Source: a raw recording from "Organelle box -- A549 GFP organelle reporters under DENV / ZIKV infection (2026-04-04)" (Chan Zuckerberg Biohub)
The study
Live A549 human lung adenocarcinoma cells, each well carrying one GFP-tagged organelle marker, were imaged in 3D on a spinning-disk confocal: uninfected, dengue-infected or Zika-infected, one well each for this marker. The collection allows organelles to be compared across conditions over time.

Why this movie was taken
It is one of 9 fields of the Zika well (C3) with this marker, not chosen for its content; fields may overlap and are not independent replicates. Left, grey: GFP-tagged NCLN, an endoplasmic reticulum marker, as a maximum projection that may not span the full cell depth (gamma 0.7, reduced in size, brightest parts can saturate). Right: label-free phase of the same field, one plane. Virus was added a few hours before filming began; exact delay and dose are not given. No channel shows which cells are infected. Five frames, at 0, 6, 12, 18 and 24 h after the first; cells can move, divide or detach unseen between them. 0.352 µm per pixel. Fixed contrast; no correction for bleaching, drift or focus. Uninfected and dengue movies share this layout.

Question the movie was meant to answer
In a well given Zika virus, do the distribution and brightness of the ER marker, and the cells' shape and number, change over 24 h, and if so in which cells and when?

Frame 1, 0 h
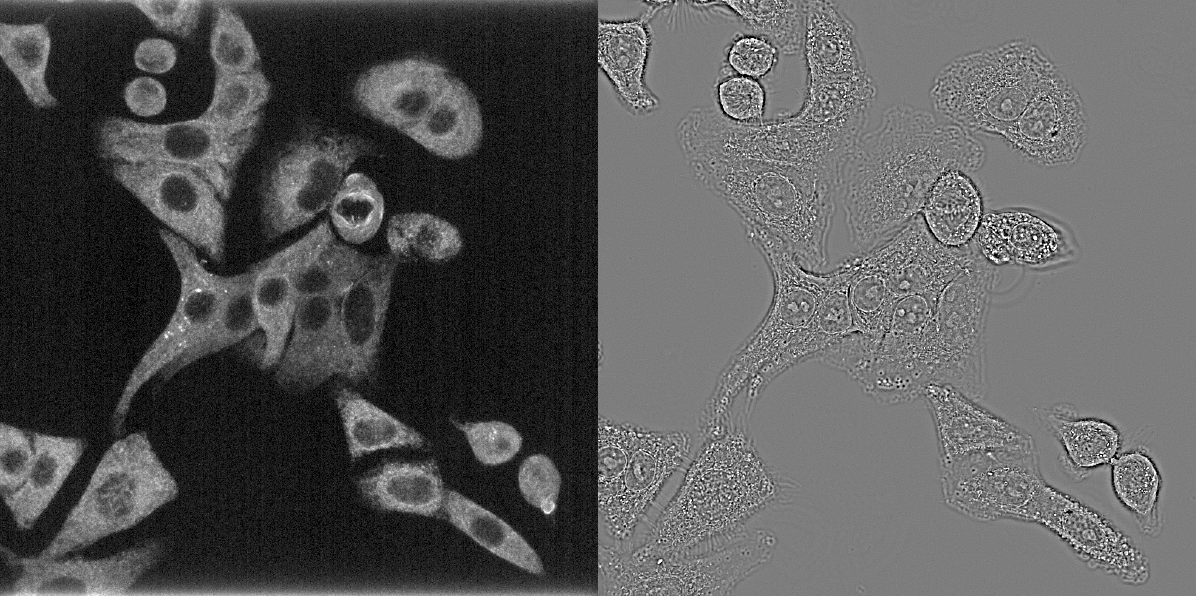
These A549 lung epithelial cells carry a GFP tag on nicalin (NCLN), a membrane protein of the endoplasmic reticulum (ER). In other work, nicalin with NOMO and TMEM147 joins ribosome-bound translocons that help build multi-spanning membrane proteins. The ER is continuous with the nuclear envelope and normally spreads outward along microtubules. Zika uses it directly: the ER makes the viral polyprotein, and its membranes fold inward to house RNA replication, often gathering beside the nucleus. The experiment asks whether that takeover redistributes this marker or damages the cells.

Most cells are still flat and attached, with nicalin filling the cytoplasm around dark nuclei and faint rims marking some nuclear envelopes. No compact juxtanuclear ER mass stands out, which fits early or absent infection; nothing here tells the two apart. One rounded cell in the central group appears to be in mitosis, its ER wrapped in bright layers around a dark central zone probably holding the spindle and chromosomes. Its granular, compact neighbour has patchy ER and may be stressed. Two rounded pairs could be recent daughters or loosely attached cells. Bright nicalin puncta in one elongated cell could be ER clusters or tagged protein in degradative compartments, so they are not by themselves a sign of virus.

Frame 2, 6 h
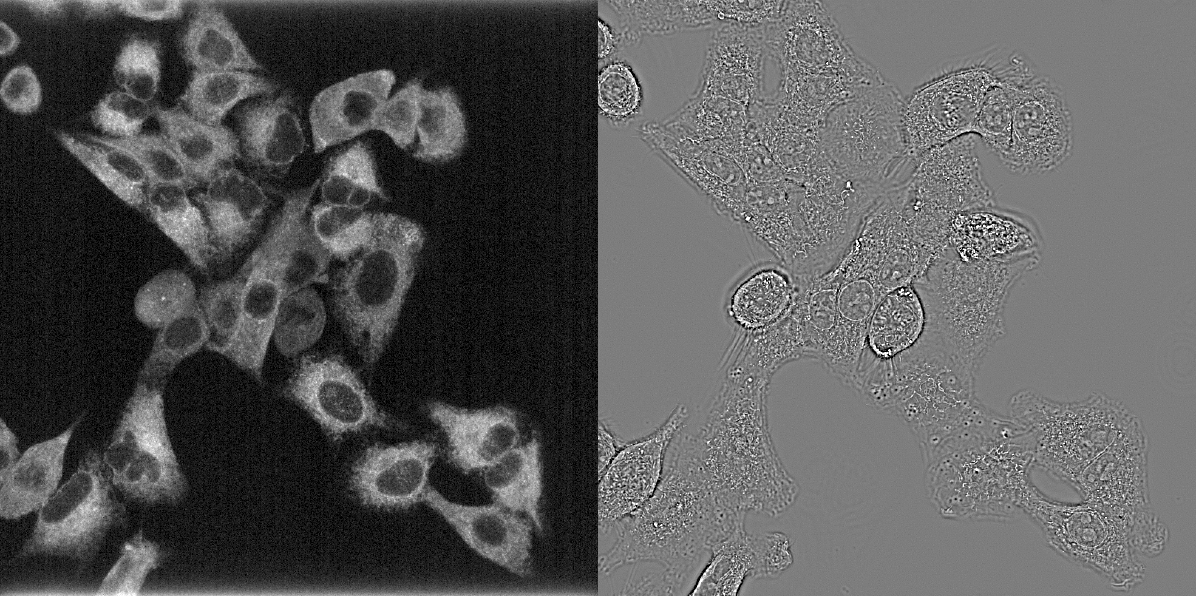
Many cells now hold their ER to one side of the nucleus, but much of this probably follows division rather than viral takeover. Nicalin is dense beside the nucleus while only the thin nuclear envelope outlines the far side. The clearest examples include two cells where the mitotic cell stood, nucleus to nucleus with ER facing outward, and the former upper rounded pair, now flattened in the same arrangement. The former lower-right pair has also flattened, so both pairs were probably recent daughters. Uninfected cells filmed alongside show similar one-sided ER after division.

Two flat upper-central cells with deeply lobed nuclei fit division less easily. Their ER sits against the nucleus and leaves a wide, faintly labelled rim; a flat cell there already had a notched nucleus with ER in its concave side at 0 h, so lobing need not be viral. Zika does gather ER and replication membranes on one side of the nucleus in A549 cells as infection advances [PMC13288479], so early infection remains possible, unproven here.

The population is still growing. Two other cells are rounded, one perhaps in mitosis given its irregular dark centre. The granular cell remains compact, with nicalin hard to make out there, which fits decline or a position outside the projected depth.

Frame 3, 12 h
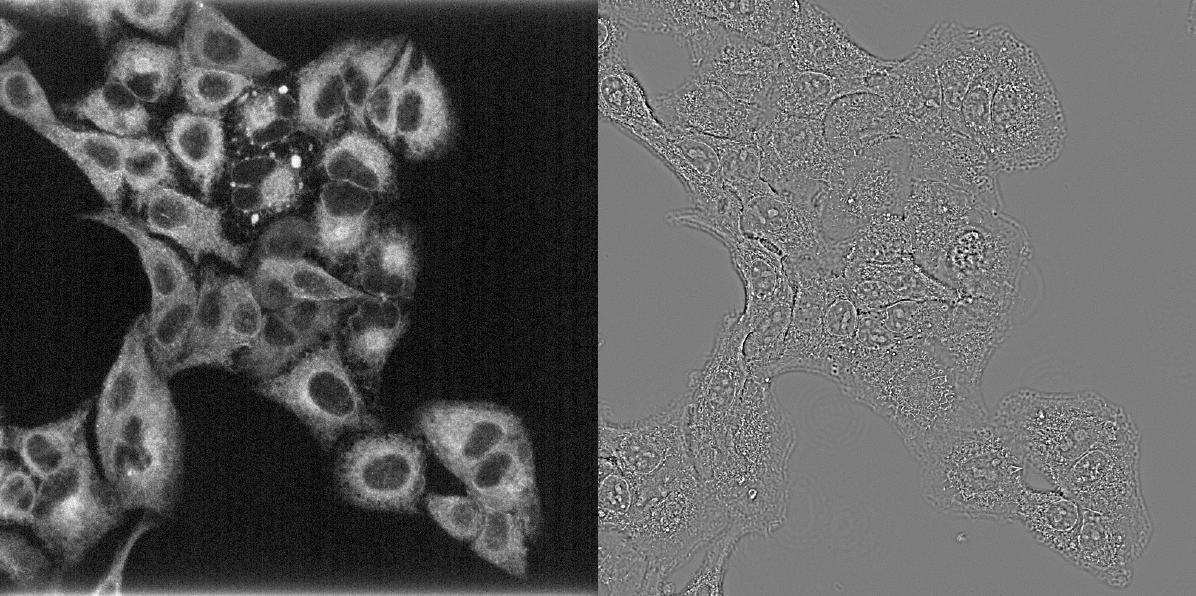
In a minority of cells the ER is condensing beside the nucleus, and in two it has withdrawn from the periphery. Those two, in the upper central group, are probably the lobed-nucleus cells of 6 h. Each keeps a compact nicalin mass against a deeply lobed or double nucleus, its outer cytoplasm nearly empty of ER apart from scattered puncta and a few intensely bright bodies. Phase shows them still flat and spread, so the marker moved without the cell shrinking.

Dense cores are also forming in cells that keep peripheral ER: a probable daughter of the 0 h mitotic cell, one of the former upper rounded pair, a lower-left cell, and two outer cells with masses on opposite sides, possibly daughters of the large cell there. Division may therefore set the asymmetry, but a tightening core goes beyond it. Zika is a reasonable guess: in A549 cells replication membranes and ER cluster at the microtubule-organising centre [PMC13288479], while in HeLa cells ER clusters merged and moved inward even without microtubules [PMC10754076]. The puncta could be such clusters, collapsed ER or degradative compartments. An uninfected field also has a few vacuolated cells with dim ER and puncta, so clearing alone is not proof of virus.

The earlier rounded cells are no longer evident, probably having divided or flattened. The granular cell has shrunk to about half its 6 h length, consistent with decline, but widespread death is not visible.

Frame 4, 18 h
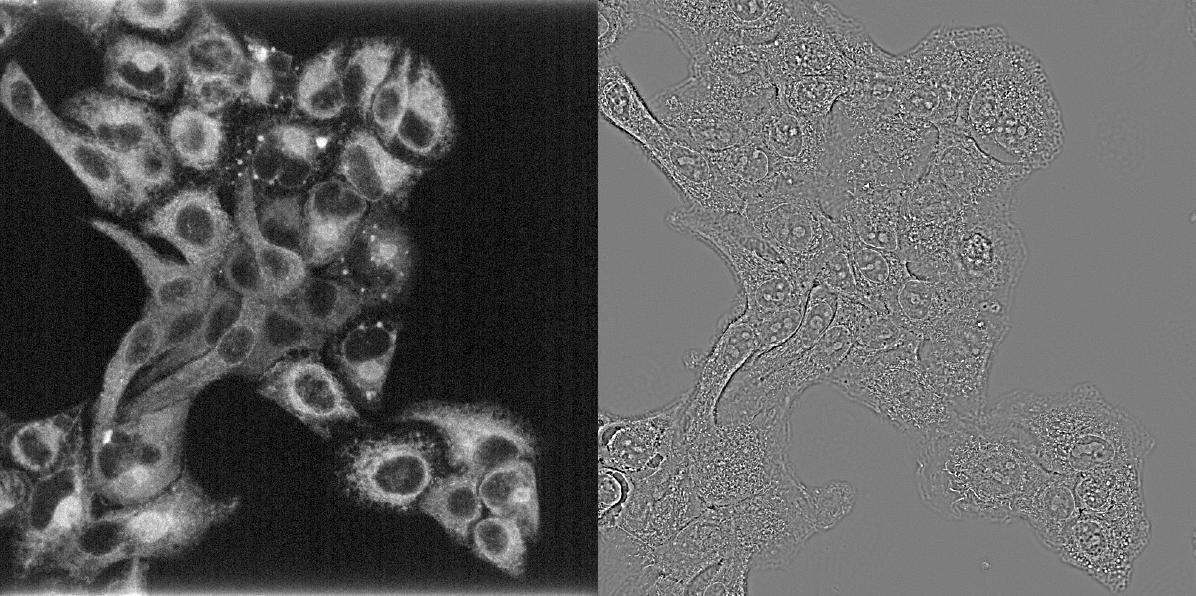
ER collapse now involves more cells, and its order is clearer. At 12 h the two outer cells held dense juxtanuclear nicalin masses with faint ER still reaching outward; now their outer cytoplasm is emptier and bright puncta surround the nucleus, resembling the upper central pair. Condensation thus seems to precede clearing and puncta, and division alone now explains these cells poorly. Viral remodelling of perinuclear ER is the likelier guess, with puncta perhaps ER fragments or degradative compartments. Several lower-left cells and one upper-left cell, whose nucleus curves around the mass, also have dense masses, perhaps earlier in the same process.

Two flat cells at the lower gap keep ER around the whole nucleus, as they have since 6 h, but one now has a more open, ragged outer network; that could be mild retraction or sharper focus. The elongated central cells retain evenly spread ER.

The sheet remains attached, without obvious mass death, though at the lower-left edge two cells have pulled back from their neighbours. The granular cell remains a small compact body, about 12 to 16 µm long, overlapping the ER mass of one outer cell. Its continued shrinkage from 6 h suggests the remnant of a dying cell lying on that cell or taken up by it; vesicles inside the cell are less likely.

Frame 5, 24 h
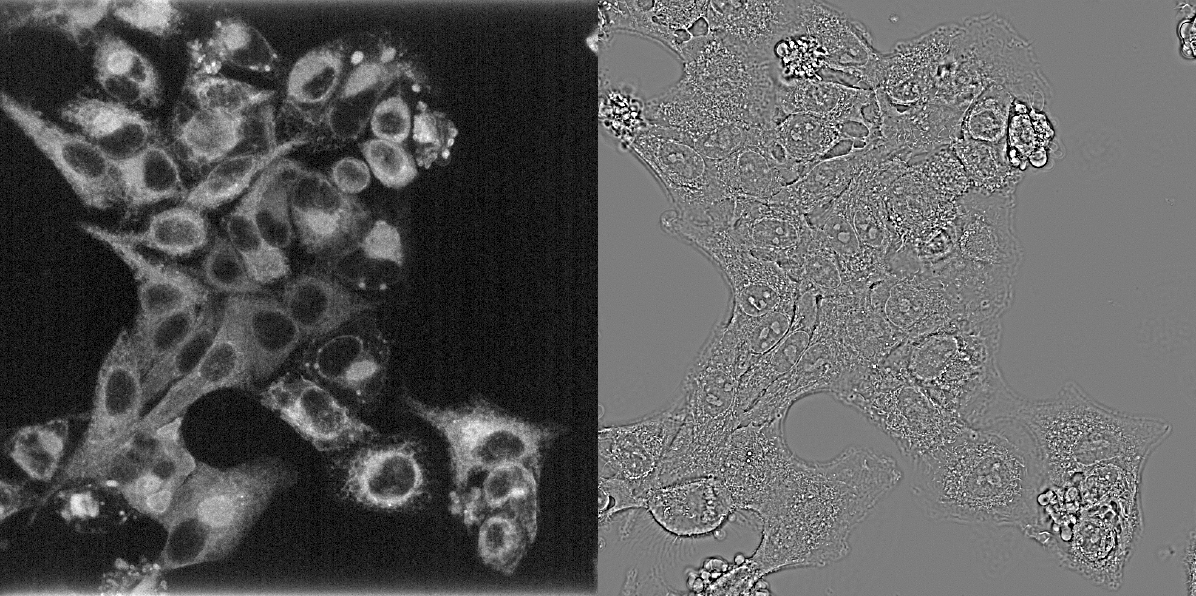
Cell death has now joined ER collapse. Phase shows several rounded, heavily blebbed cells or remnants at the upper and left edges, lower-right island and bottom; in some, nicalin is broken into bright vesicles, as expected when a dying cell's ER fragments. Uninfected fields filmed alongside show no comparable burst, while another Zika field and a dengue field do, so infection is the likely cause, though not one special to Zika. ER stress and apoptosis follow Zika infection in trophoblasts [PMC7838309], but A549 cells with intact RIG-I sensing resisted killing for days in one low-dose study [PMC7349056]. No death or infection marker settles it, and detached cells could have settled here.

Collapse has also reached the upper-right group, where one cell now has a compact ER mass, cleared cytoplasm around its nucleus and bright bodies. The lower cell of the upper central pair can no longer be recognised: its mass and puncta are gone and neighbours fill its place, so it may have died, detached or changed form. One lower-left cell with a dense mass at 18 h probably became the one now holding an irregular bright clump in almost empty cytoplasm, its outline rounded in phase. Collapse need not kill quickly: the two outer cells keep compact ER masses within still-flat cytoplasm. Nearby, one gap-side cell now has patchy, lopsided ER, while its neighbour keeps a perinuclear ring.

The elongated central cells retain evenly spread ER, so damage remains uneven; they may be uninfected, infected later or more resistant.

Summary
Nicalin marks the ER, the membrane network where Zika is known to make its polyprotein and house RNA replication. At 0 h most A549 cells spread ER throughout their cytoplasm; one rounded cell was probably in mitosis. By 6 h many had ER to one side of the nucleus, but much of this was in probable recent daughters and uninfected cells show it too. At 12 h dense cores had formed in several cells, and the upper central pair held compact juxtanuclear masses, with puncta scattered through almost ER-free cytoplasm, yet stayed flat. At 18 h two outer cells had followed, suggesting that condensation precedes clearing. By 24 h collapse had reached the upper-right group, and blebbed, fragmented cells or remnants had appeared at several edges, while other collapsed cells remained attached. The elongated central cells kept evenly spread ER. Viral remodelling of perinuclear ER from about 12 h, followed in some cells by death, is the likeliest reading, but infection was not marked.

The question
The movie answers partly. ER distribution changes: one-sided ER at 6 h is not distinctive, but compact masses become commoner by 12 to 18 h and remain common at 24 h, when about 15 were detected here against one or two in each of three uninfected fields, whose ER became more even instead. A second Zika field and a dengue field also had many masses, so the change fits infection but is not specific to Zika. Nicalin brightens locally in masses and puncta; no lasting overall change in brightness can be claimed without bleaching correction. Cells become more numerous between 0 and 12 h, through division, migration or both, and cover about 55% of the field at 0 h and 69% at 24 h. Most stay flat; heavily blebbed bodies are prominent only at 24 h, and not in the uninfected fields. With one well per condition and no infection marker, well effects remain possible. Six-hour gaps leave identities and the collapse-to-death link uncertain.

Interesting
1. Nuclei often indent or lobe where they face the ER mass. The mass, or cytoskeleton gathered around it, may press on the nucleus. The association is fairly clear, the cause is not: one nucleus was already notched at 0 h, a probable daughter of the mitotic cell had its nucleus in pieces at 6 h, and failed division could do the same. In A549 cells replication membranes gather by a microtubule- and HDAC6-dependent, aggresome-like route inside a vimentin cage [PMC13288479], whereas in HeLa cells cluster movement resisted microtubule drugs for a few hours [PMC10754076]. Test with tubulin, vimentin, lamin and viral NS3 staining, and with dynein or HDAC6 inhibition.

2. Cells lose peripheral nicalin without losing their spread shape, and the outer right-hand cells appear to persist this way from 18 to 24 h. Either the ER itself withdraws or nicalin alone is redistributed, with puncta perhaps reflecting ER-phagy. I am confident of the mismatch, not of its mechanism; a few vacuolated uninfected cells also had dim ER with puncta. Test with a second ER marker, LAMP1 and autophagy inhibitors.

3. The elongated central cells keep diffuse ER beside collapsing neighbours. They may be uninfected, infected later or protected by interferon, which strongly restricts Zika in A549 cells [PMC7290589]; this is a guess. Test with a live infection reporter, frequent imaging and JAK inhibition, asking also whether spared cells divide more.

